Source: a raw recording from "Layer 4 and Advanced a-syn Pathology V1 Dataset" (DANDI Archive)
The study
Alpha-synuclein preformed fibrils, which seed Lewy-like aggregates, were injected into mouse primary visual cortex (V1), and neuronal calcium was imaged there in living mice: layer 4 at 3-6 months after injection, and another mouse line at a later stage.

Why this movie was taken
It is one of many recordings made to follow V1 activity over months. This is a spontaneous activity run in Scnn1a-Cre:GCaMP8s mouse 1459 at 4 months; the file does not say whether the mouse received fibrils or was a control. GCaMP8s, mainly in layer 4 excitatory neurons, brightens when they fire; it does not label aggregates. Left: fluorescence at fixed contrast. Right: same field, rise above each pixel's 30th percentile in this clip (black 0%, white +66% dF/F); fine speckle is noise, embossed edges are tissue motion. The 150 frames run from 0 to 59.6 s of the clip, 0.4 s apart, each averaging 4 raw frames taken at 10 Hz (raw frames 1921-2520 of 3000), so faster changes are blurred. Frames were rigidly aligned and smoothed. Spatial scale is not recorded; orientation may be rotated or mirrored.

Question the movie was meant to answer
Which cells in this field change in calcium signal without a stated stimulus, when, how often, and are any changes shared between cells? The clip was not chosen for its content and may be uneventful.

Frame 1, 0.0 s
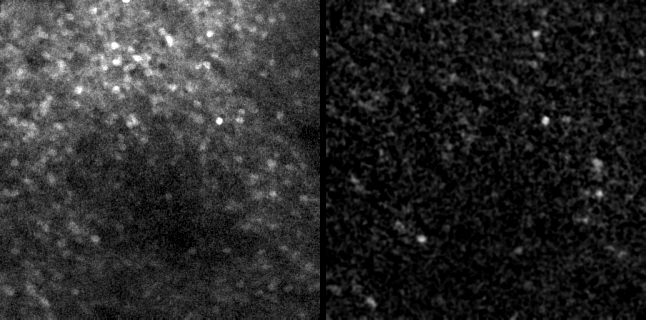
The cells here are mainly layer 4 excitatory neurons of mouse V1, the main cortical targets of visual thalamic input, which they pass on to layer 2/3 while exciting one another and being held in check by local inhibitory cells. When a neuron spikes, voltage-gated channels admit calcium, GCaMP8s binds it and brightens, and pumps and buffers then restore the resting level. With no stated stimulus, firing would come from ongoing thalamic and recurrent drive, shaped by arousal and movement. The run asks which cells fire, how often, and whether together; the study asks whether synuclein pathology alters this, though this mouse's treatment is unknown.

At the start, the network is in a sparse state. Only a handful of somata stand clearly above their own baseline, the strongest being a compact cell at the edge of the densely labelled patch, with others scattered among the sparser cells around the dim central zone. Most cells in the dense patch are bright but show little rise, so their brightness probably reflects expression or resting calcium rather than current firing. The dim zone may lie under a vessel or hold few expressing cells; it cannot be read as silent or lost neurons. One frame cannot show whether the active cells began together.

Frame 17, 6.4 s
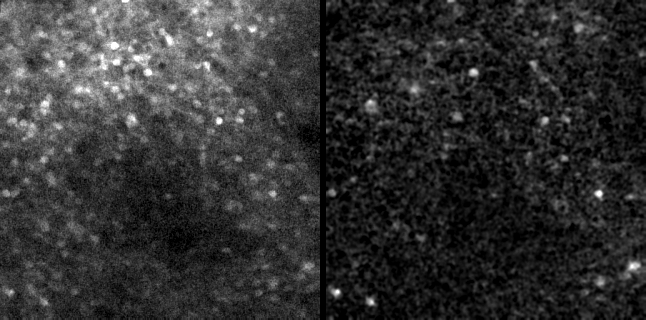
Activity passes among different layer 4 cells rather than rising across the whole network. The cell at the patch edge weakens somewhat after 2 s but recovers and is still raised at 6.4 s, so it probably keeps firing at a varying rate. Another in the upper dense patch climbs by 1.2 s, stays high to about 5.6 s and is nearly back to baseline at 6.4 s. Because GCaMP8s typically decays within a second, such plateaus probably reflect repeated spiking. A cell bordering the dim zone rises sharply at 3.2 s and fades over about 3 s, so that margin holds responsive neurons. One right-flank cell falls to baseline by 2 s, then recovers strongly by 4.4 s: a second bout of firing.

By 6.4 s several dense-patch cells and others at the lower margins are raised together, while the whole field brightens by about 5% and a thin process shows faintly. Shared input, perhaps an arousal change, could recruit them. However, the lower-left cells rose earlier, at 4.8 s, and no more cells start near 6.4 s than independent firing could produce by chance.

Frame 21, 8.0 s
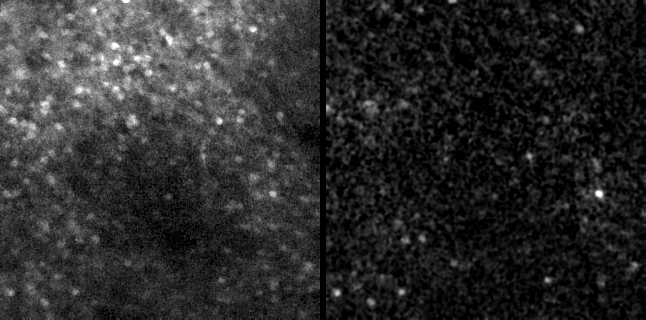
The loosely shared episode ends within about a second and a half, and its cells leave it at different times, which suits neurons following their own firing histories better than a locked network burst. The dense-patch soma that was high at 6.4 s declines steadily to near baseline by 8.0 s. The patch-edge cell, raised since the start, weakens only from 7.2 s, and the lower-right group dims over much the same time. The diffuse lift in the patch lingers to 7.2 s, then drops along with the thin process; falling neuropil calcium or a return of focus could both explain this.

The right-flank cell does not join the decline. It has stayed high since about 4.4 s and is strong again at 7.6–8.0 s, so it is probably still spiking repeatedly. A cell at the upper right margin climbs throughout and is strong by 8.0 s, and a few cells below the dim zone rise by 8.0 s, including a close pair to its lower left, so sparse activity moves to other neurons rather than stopping.

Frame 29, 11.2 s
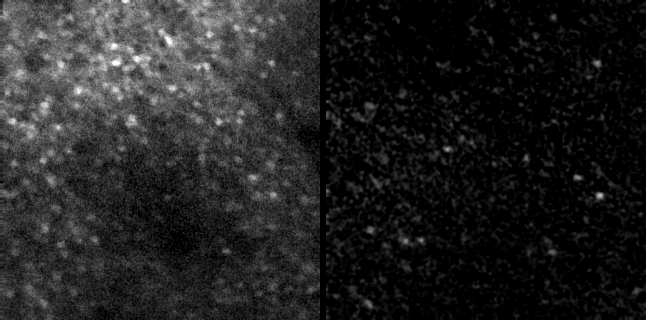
Firing now spreads along the sparser right flank with staggered, overlapping onsets rather than one synchronous event. A cell at the upper right margin goes from baseline at 9.2 s to strongly raised at 9.6 s, then dims gradually through 11.2 s. This fast rise and slow fall fits a spike burst, with calcium clearance probably slowed by a few later spikes. A cell below it starts in the same interval, peaks at 10.0 s and has halved by 10.4 s, so a brief input common to those two is possible. A third, close to the persistent right-flank cell, builds later, from 10.0 to 10.8 s. That persistent cell has been raised for almost 7 s and is now weakening, as if its drive were waning.

The close pair beside the dim zone also stays raised, one cell peaking near 10.0 s, so sustained firing is not unique to one neuron. A faint lift of 3–4% covers the whole field from 9.2 to 10.4 s and is gone by 10.8 s. Shared neuropil input could link it to the flank's onsets, but so even a change could also be optical.

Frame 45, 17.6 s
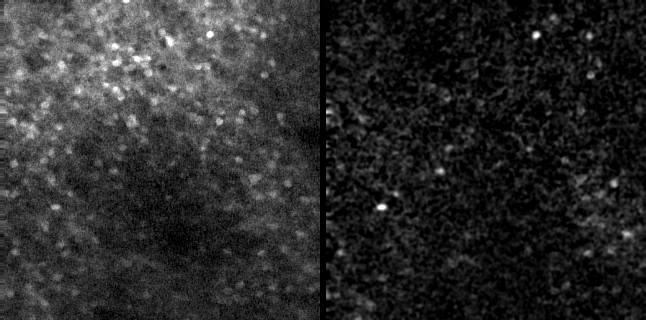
Firing shifts to new cells, and several of them show that single layer 4 neurons can fire in repeated bouts. The persistent right-flank cell is near baseline by 13.2 s, as spiking stops and calcium is cleared; the close pair also fades by 14.4 s. A cell at the left edge rises sharply at 12.4 s and dwindles over about 2 s. A neuron on the dim zone's left margin follows, peaking near 13.6 s, weakening to 16.4 s and strong again at 17.6 s. A cell in the upper right of the dense patch rises by 12.4 s, wanes, then recovers by 16.4 s, and one at the upper right margin fires at 12.8 s and again, more strongly, from 14.8 to 16.4 s. These bouts are staggered, so one common trigger is unlikely.

At 13.2 s a soma and the thin process near it brighten together, perhaps as one neuron's dendrite. The process brightens again at 16.4 s with little somatic rise, so it may be a separate fibre or a focal shift.

At 14.4 s the whole field, the dim zone included, dims by about 10%, so that lull is probably partly optical. The right flank then gains a regional lift with several somata, suggesting local shared input.

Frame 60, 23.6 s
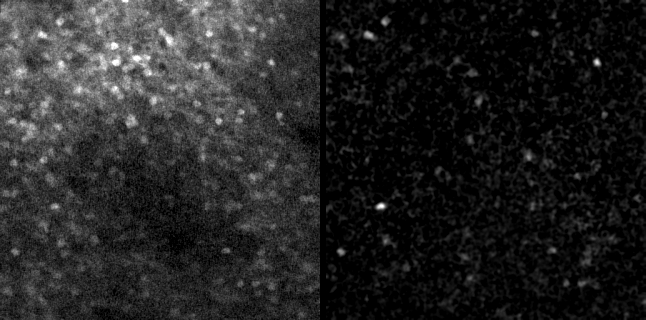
Layer 4 activity again moves between cells, but now some widely separated neurons share a slow envelope. A cell at the upper right margin, only modestly raised at 19.6 s, is strong by 20.0 s, dips at 20.8 s and holds a plateau from 21.2 to 23.2 s, weakening only slightly by 23.6 s. Two neighbours in the far upper left of the dense patch build more slowly, peak near 22–23 s and then decline. These sustained rises suggest repeated spiking rather than one burst. Common drive is possible, but a single coincidence cannot establish it.

The right flank's diffuse lift disappears by 19.6 s, just as two cells there become strong; they then fade at different rates. The dim-zone margin neuron stays raised throughout, as if driven repeatedly, and a lower-left cell, faintly raised before, is strong from 19.6 to 20.4 s and weaker by 23.6 s.

The thin process shows at 19.6–20.8 s, whereas a compact spot stands near its place at 18.4 and 23.6 s. This alternation fits a focal shift, though dendritic calcium remains possible.

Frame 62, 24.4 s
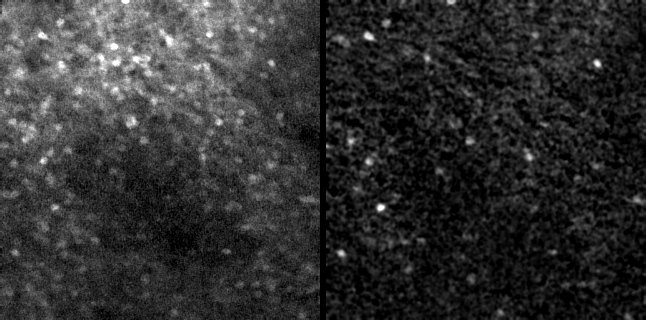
A few more layer 4 cells join the ongoing activity while those already active mostly keep firing, so activity adds neurons here rather than handing over. Two neurons on the left flank lift faintly at 24.0 s and are clear by 24.4 s, and a cell on the dim zone's upper border strengthens by 24.0 s and holds. Their close onsets could reflect shared local input, though two frames cannot show that. The dim-zone margin neuron, the upper right margin cell and one far upper left cell stay raised, probably through continued spiking, while that last cell's neighbour fades further. A lower-right pair rises only briefly at 24.0 s.

At 24.4 s a streaky lift spreads across the upper field, which looks more like tissue movement than neuropil calcium. The left-flank pair began rising earlier, so motion alone is an unlikely cause. The compact spot beside the thin process brightens at 24.0 s; its origin stays unresolved.

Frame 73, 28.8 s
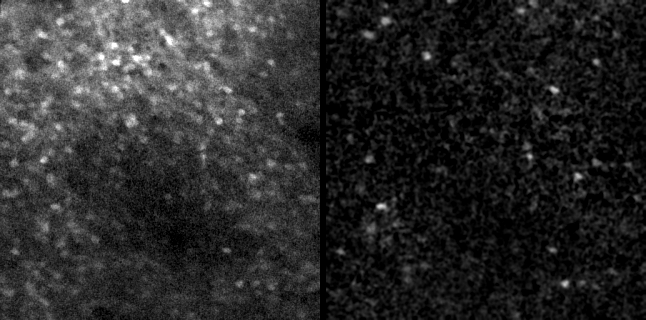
Layer 4 firing turns over again, and neurons that looked coupled behave differently. Of the left-flank pair, one fades after 25.2 s while the other dips then, recovers and peaks near 27.2 s, so the near-matched onset at 24 s may have been coincidence or a brief common input. The far upper left cell and the upper right margin cell, by contrast, wane together from about 24.4 s, with shared dips near 26.8 and 28.0 s, so their slow envelope holds although they sit at opposite sides of the field. Common long-range drive is possible, but one slow decline could still match by chance. The upper left cell's neighbour departs from it, being raised again by 28.8 s.

A right-flank neuron switches on by 26.0 s, dips at 28.0 s and returns by 28.4 s, probably two bouts. A lower-right cell builds from 27.2 s, and one near the dense patch's right edge builds from 26.8 s to its strongest at 28.8 s, as accumulating spikes would. The dim-zone margin neuron remains raised, likely still spiking.

The upper streaks vanish by 25.2 s, supporting motion. A patchy lift at 26.0–26.4 s could be neuropil calcium or focus. The bright point along the thin process changes position, which favours focal shift without excluding dendritic calcium.

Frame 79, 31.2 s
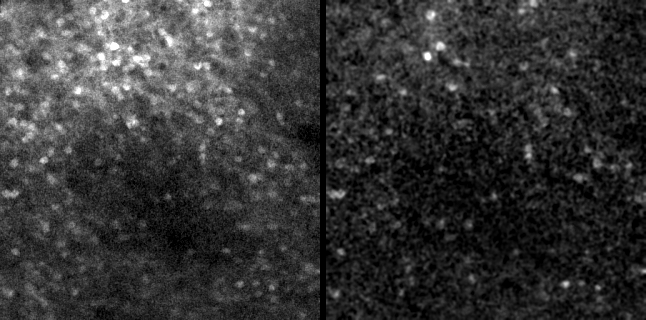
Layer 4 activity falls to a few neurons, then begins to build again around one already firing cell in the dense patch. That cell is moderately raised at 28.8–29.6 s and stronger from 30.0 s through 31.2 s, as if its firing rate rises enough for calcium to accumulate. A close neighbour lifts faintly from 30.0 s and is clear only at 31.2 s, when another soma farther up also appears. These staggered onsets suggest that local excitation or shared input is recruiting cells, though their connections are unknown.

Meanwhile the far upper left cells and the lower-left cell bordering the dim zone fade by about 30.4 s. The cell near the patch's right edge weakens to about half by 30.4–30.8 s but lifts again at 31.2 s, so it probably keeps firing at a low rate. A right-flank cell dips at 29.2 s, then returns, probably with a new bout, and a lower-right cell stays raised throughout.

A diffuse lift spreads over the upper field at 30.8–31.2 s. Neuropil calcium from broader drive could cause it, but the thin process strengthens too, so a focal shift may contribute.

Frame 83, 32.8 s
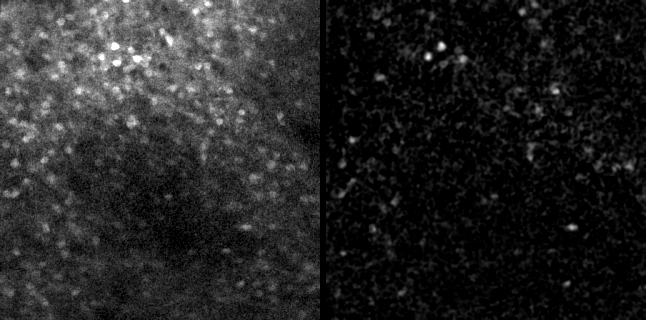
Layer 4 recruitment widens briefly at 31.6–32.4 s, then narrows by 32.8 s to a few cells led by a close dense-patch pair. About twenty cells are raised at the peak, roughly twice the usual number, and more start than independent firing would readily give, so a brief shared drive is plausible. The pair stays high through 32.8 s, so calcium entry is probably renewed by repeated spikes. Their overlap fits shared drive or mutual excitation, but does not prove connection. The soma farther up halves by 32.0 s and another below the pair falls near baseline, like brief bursts, while a row of right-flank cells shows together at 31.6–32.4 s.

Two neighbours of the pair brighten together at 32.0 s and weaken by 32.8 s. Local spread is possible, but one appears as a ring where a dark patch had been, and a streak preceded the other, so movement of bright somata may contribute.

The lift is strongest over the dense patch, about 11% against 3–4% elsewhere, and is nearly gone by 32.8 s. Labelled structures brighten more than the dark gaps between them, with no loss of sharpness, which favours calcium over defocus. Against that decline, a lower-right neuron rises from 32.4 to 32.8 s, probably starting its own burst.

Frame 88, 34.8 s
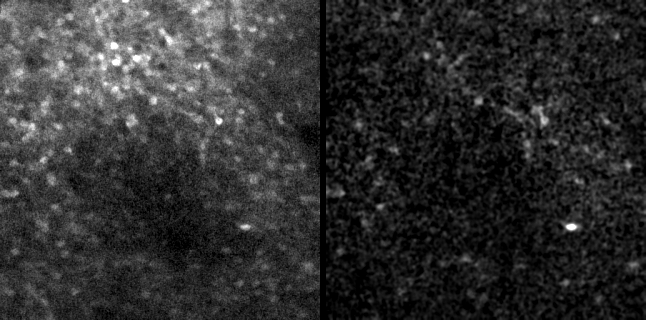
Layer 4 firing drains from the dense patch and concentrates in one neuron by the dim zone's lower right margin. That cell, just rising at 32.8 s, is strong by 33.2 s and still climbing at 34.8 s, when its fluorescence has about doubled. A rise this long outlasts GCaMP8s decay, so it is probably firing repeatedly. The close dense-patch pair fades together from 32.8 s and is weak by 34.4 s, as does a cell near the patch's right edge. The pair's matched decline fits waning shared drive, but falls within a wider lull at 33.6–34.0 s. The lower-right cell's independence suggests that its own inputs sustain it.

The patch-edge neuron that was active at the start of the clip begins a new bout, faint at 34.0 s and clear by 34.4 s. A short process joined to its soma brightens as the soma does and is strong at 34.8 s, which fits calcium in its own dendrite. At 34.8 s a 4–7% lift also spreads across the field, and other thin processes show farther off, so broad input, activity in other fibres or a focal shift could add to the pattern.

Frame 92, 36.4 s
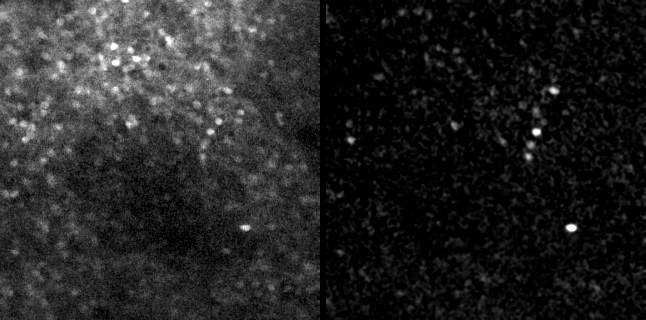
A new local group of neurons becomes active at the dense patch's lower right margin while the broad lift drains away. One soma there is faint at 35.6 s, strong at 36.0 s and still high at 36.4 s, consistent with a fresh spike burst. A neuron farther up the right margin follows, clear at 36.0 s and brighter at 36.4 s, so shared local input or recruitment is possible, though unproven. Below the first soma, beads along a thin process persist; the lowest is already bright at 35.6 s, before the soma peaks. They could be calcium in its dendrite or separate structures moving into focus.

The neighbouring patch-edge soma looks ring-like at 35.2 s, the usual look of a cell body whose nucleus excludes the indicator, and fades together with its attached process, as a waning bout would. A left-flank cell also strengthens. The lower-right neuron goes on building to its peak near 36 s, about two and a half times its resting fluorescence, so its spiking probably continues independently of these changes.

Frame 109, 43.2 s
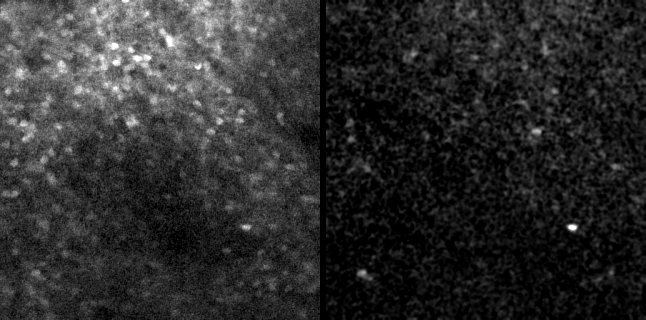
Layer 4 activity thins until one neuron dominates, as the recently recruited pair at the dense patch's right margin winds down. Both margin somata stay high through 39.2 s and begin to fall together, but the lower one is near baseline by 42.0 s while the upper keeps a weak plateau through 43.2 s. Having risen within about half a second of each other and tracked closely in between, they fit shared input better than before, though one joint episode cannot prove it. The beads below the lower soma fade by 38.8 s while it is still strong, which weakens the dendrite reading, although thin dendrites can clear calcium faster than somata.

The lower-right neuron has now been raised for about 10 s and settles by 40–43 s to roughly two thirds of its peak. Repeated spiking is most likely, but slow calcium clearance cannot be excluded. A left-flank cell is raised at 38.8 s and half as strong by 40.0 s.

A lower-left neuron lifts faintly from about 40.4 s and is clear from 42.4 s, probably starting to fire. The lower margin soma also rebounds from 42.4 s, before the upper-field lift of 43.2 s, so a little renewed firing is likelier than neuropil or focus.

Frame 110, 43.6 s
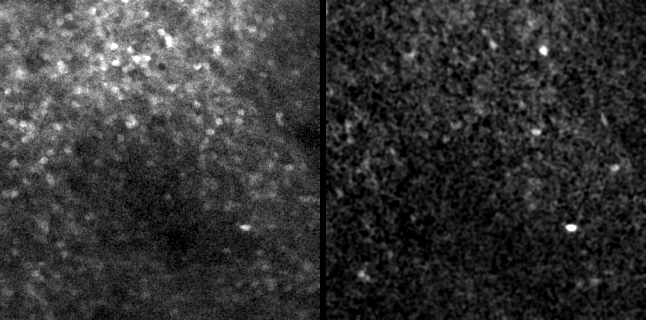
A layer 4 neuron near the dense patch's right edge fires, ending the near-monopoly of the lower-right cell. It is only faintly raised at 43.2 s and strongly raised at 43.6 s, so calcium enters within roughly one averaged interval, as in a short spike burst. It lies well above both cells of the right-margin pair and had been silent until now, so it is a newly recruited neuron.

The lower-right neuron stays high, probably still spiking. The lower-left neuron holds its modest rise, the lower margin soma strengthens slightly and a right-flank cell does too.

A diffuse lift now extends beyond the upper field, brightening the whole of it by about 7% and the dim zone by 5%. Broad neuropil input is possible, and short streaks suggest some movement, but the field as a whole stays as sharp as before, so a loss of focus is unlikely. The new burst is too compact and strong for movement to be its likeliest cause.

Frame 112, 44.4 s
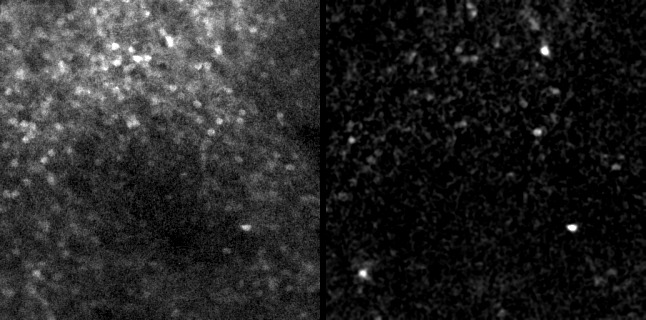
Four widely separated layer 4 neurons now stay active while the diffuse lift collapses around them, which separates their firing from the background change. The neuron near the dense patch's right edge remains strongly raised through 44.4 s, so its burst probably includes several later spikes. The lower margin soma strengthens at 44.0 s and keeps most of that rise at 44.4 s without the lift, making real firing likelier than neuropil or focus. The lower-right neuron continues unchanged.

The lower-left neuron stays modest through 44.0 s, then brightens sharply at 44.4 s, as a burst added to weaker ongoing firing would. These staggered rises argue against a single synchronous trigger, though a slower shared drive remains possible.

The lift persists at 44.0 s and is gone by 44.4 s, in the dim zone as well as the dense patch. Bright somata and their surroundings dim in nearly the same proportion and the field is no sharper afterwards, so an optical change or falling neuropil calcium explains it better than tissue settling back into focus. The right-flank cell weakens by 44.0 s.

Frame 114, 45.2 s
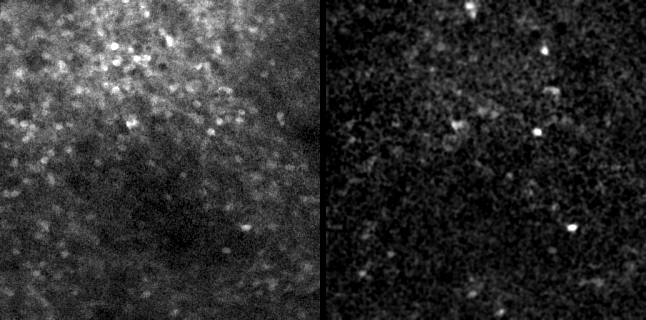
Several layer 4 neurons brighten together at 45.2 s, just as the lower-left cell's burst subsides, so activity widens again after a brief lull at 44.8 s. The lower-left neuron weakens at 44.8 s and is about half its peak at 45.2 s; GCaMP8s would fall further if spiking had stopped, so some firing probably continues. The neuron near the patch's right edge also dims modestly at 45.2 s, whereas the lower margin soma strengthens and the lower-right cell stays high, both probably still spiking.

The brighter newcomers are a soma at the top of the dense patch, which had been building since about 44 s, one on the dim zone's upper border and two at the bottom of the field. Their wide spacing would fit a brief shared drive. However, a diffuse lift returns in the same frame, a margin cell that was faint and compact becomes an arc, and dark spots appear beside the right-edge neuron. Tissue movement or a focal shift could therefore explain part of this apparent synchrony, and a single frame cannot confirm joint firing.

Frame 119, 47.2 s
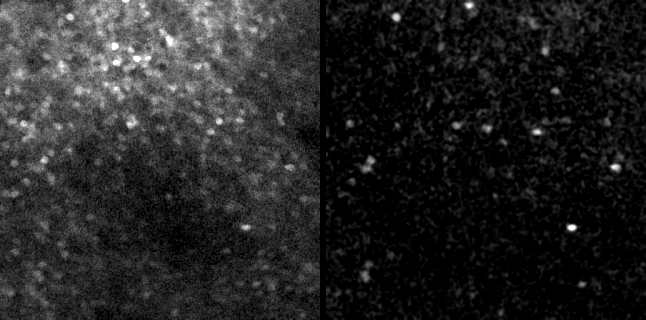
Layer 4 activity really does widen here, with neurons in separate regions joining within about a second while the background falls away. Around 46.0 s a dense-patch soma, the later starter of the close pair active at 31–33 s, jumps up and then fades over the next second, as after one burst. Its former partner stays silent, so the two are not obligately coupled. Two left-flank cells brighten in the same frame and fade more slowly. A far upper left cell and a right-flank cell also start around 46.0 s and build to strong signals by 46.8–47.2 s, probably by accumulating spikes. More cells start at 45.6–46.0 s than independent firing would be expected to give, which supports a brief common drive, though the differing courses argue against a locked burst.

The diffuse lift recedes after 46.4 s, yet the soma at the top of the patch and, more weakly, the dim-zone border cell remain raised, which supports real firing at 45.2 s. The two bottom cells fade, and the arc resolves into a compact soma, consistent with motion. The lower margin soma drops by 46.0 s and rebounds at 46.4 s: either a new bout or a focal shift. The lower-right neuron probably keeps spiking throughout.

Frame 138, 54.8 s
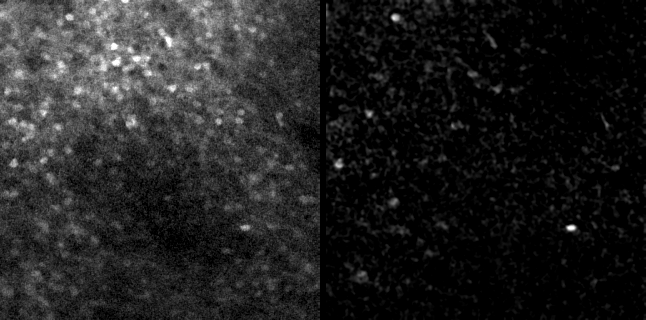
The joint episode dissolves, and the lower-right layer 4 neuron reveals separate bouts of firing. It loses more than half its signal between 47.2 and 49.2 s and is strong again by 50.8 s. A fall this quick makes slow calcium clearance an unlikely cause of its long plateau, so repeated spiking fits better; the image stays as sharp, so focus is an unlikely cause of the dip.

The others leave unevenly. The right-flank cell fades by 48.4 s and the lower margin cell weakens, rebounding at 49.6 s, as its upper partner in the right-margin pair peaks; the two share this later activity less closely than their first episode. The right-edge neuron that fired at 43.6 s wanes. A lower-left cell rises again from 49.2 to 51.2 s, and a neuron within the dim zone fires from 49.2 s, peaking at 50.4 s.

At 52.4 s every part of the field, dim zone included, dims by about 12% in proportion, which suggests an optical change more than network silence. A left-flank neuron then fires sharply at 54.0 s, along with a few right-flank cells, and is already decaying by 54.8 s. The far upper left cell is raised again and another left-flank soma is rising at 54.8 s. Thin processes appear in distant places too, so movement could add a little.

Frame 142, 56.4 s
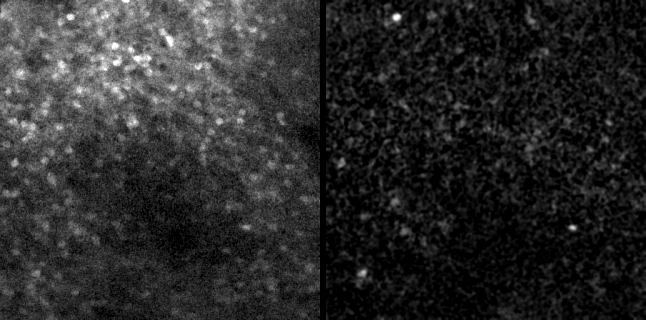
Layer 4 activity narrows to a few persistent neurons, while a lower-left cell strengthens as the field brightens. That cell is faint at 54.8–55.2 s, begins to rise at 55.6 s when the background is lowest, and is strong by 56.0–56.4 s, so renewed spiking is likelier than the diffuse lift as its cause. The far upper left cell dips slightly, then strengthens by 56.4 s, probably through continued firing. The lower-right neuron weakens but stays raised, as if its firing rate were falling.

The two left-flank somata follow separate courses. The upper one, which peaked at 54.0 s, completes its decay by 55.6 s, the course expected of a single burst being cleared; the lower one dips and is raised again at 56.0–56.4 s.

From 56.0 s a grainy lift spreads across the field, including the dim zone. It mostly returns the field to its usual brightness after an even dimming of 8–9% at 55.2–55.6 s, in which bright and dark structures fell in proportion. An optical recovery is therefore likelier than synchronous neuropil input.

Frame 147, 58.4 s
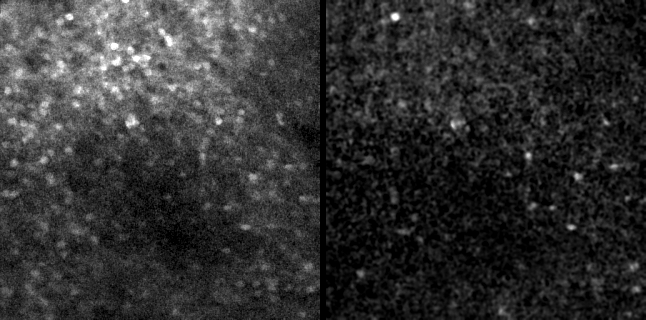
Firing passes from the left side of the field to neurons along the dense patch's lower margin, while the far upper left cell keeps its strong signal throughout, probably by repeated spiking. The lower-left neuron weakens from 56.8 s and is faint by 57.6 s, so its renewed bout was short; a cell at the left edge also peaks at 56.8 s and then fades. Two margin neurons, the dim-zone border cell that joined the recruitment at 45 s and the patch-edge cell, are faint to modest at 57.2–57.6 s and peak together at 58.0 s; the first is still raised at 58.4 s while the second halves. Both look like fresh bursts, and brief shared input is possible. A right-flank cell appears at 57.2 s, dips at 58.0 s and returns. The lower-right neuron dims slightly near the end.

The field-wide lift eases by 57.6 s, then returns mainly over the dense patch at 58.0–58.4 s, about 8% there against 2% in the dim zone. That regional spread could reflect neuropil input shared with the margin cells. However, the process's bright point reappears and several small spots emerge on the right flank at 58.4 s, so a focal shift may explain part of it.

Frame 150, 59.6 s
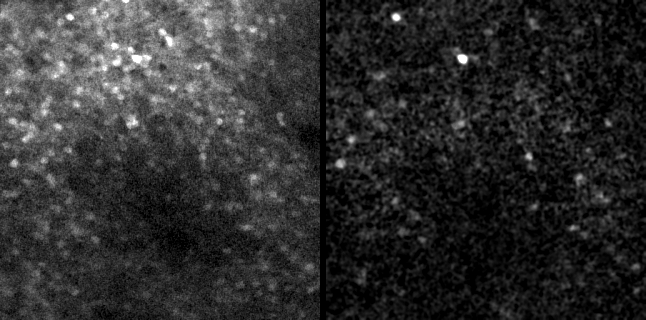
A layer 4 neuron among the brightest dense-patch somata starts firing abruptly: it is at baseline at 58.4 s, strongly raised by 58.8 s and still high at 59.6 s, so an initial burst is probably followed by further spikes. A left-flank cell begins in the same interval but follows its own course, ring-like at 58.8 s, peaking at 59.2 s and weakening at 59.6 s as a neighbour appears. Brief shared input could start both, but one matched onset is weak evidence. Meanwhile the lower margin neuron fades after 58.4 s, and the far upper left cell stays strong, probably still spiking.

The process's bright point and a right-flank cell fade together by 59.2 s and return together at 59.6 s, so focus probably explains much of their shared change. The lower-right neuron is now weak, its long activity waning.

Across the clip, firing is sparse and mostly staggered, with persistent cells, repeated bouts and a few loosely shared episodes; none of this reveals the mouse's treatment.

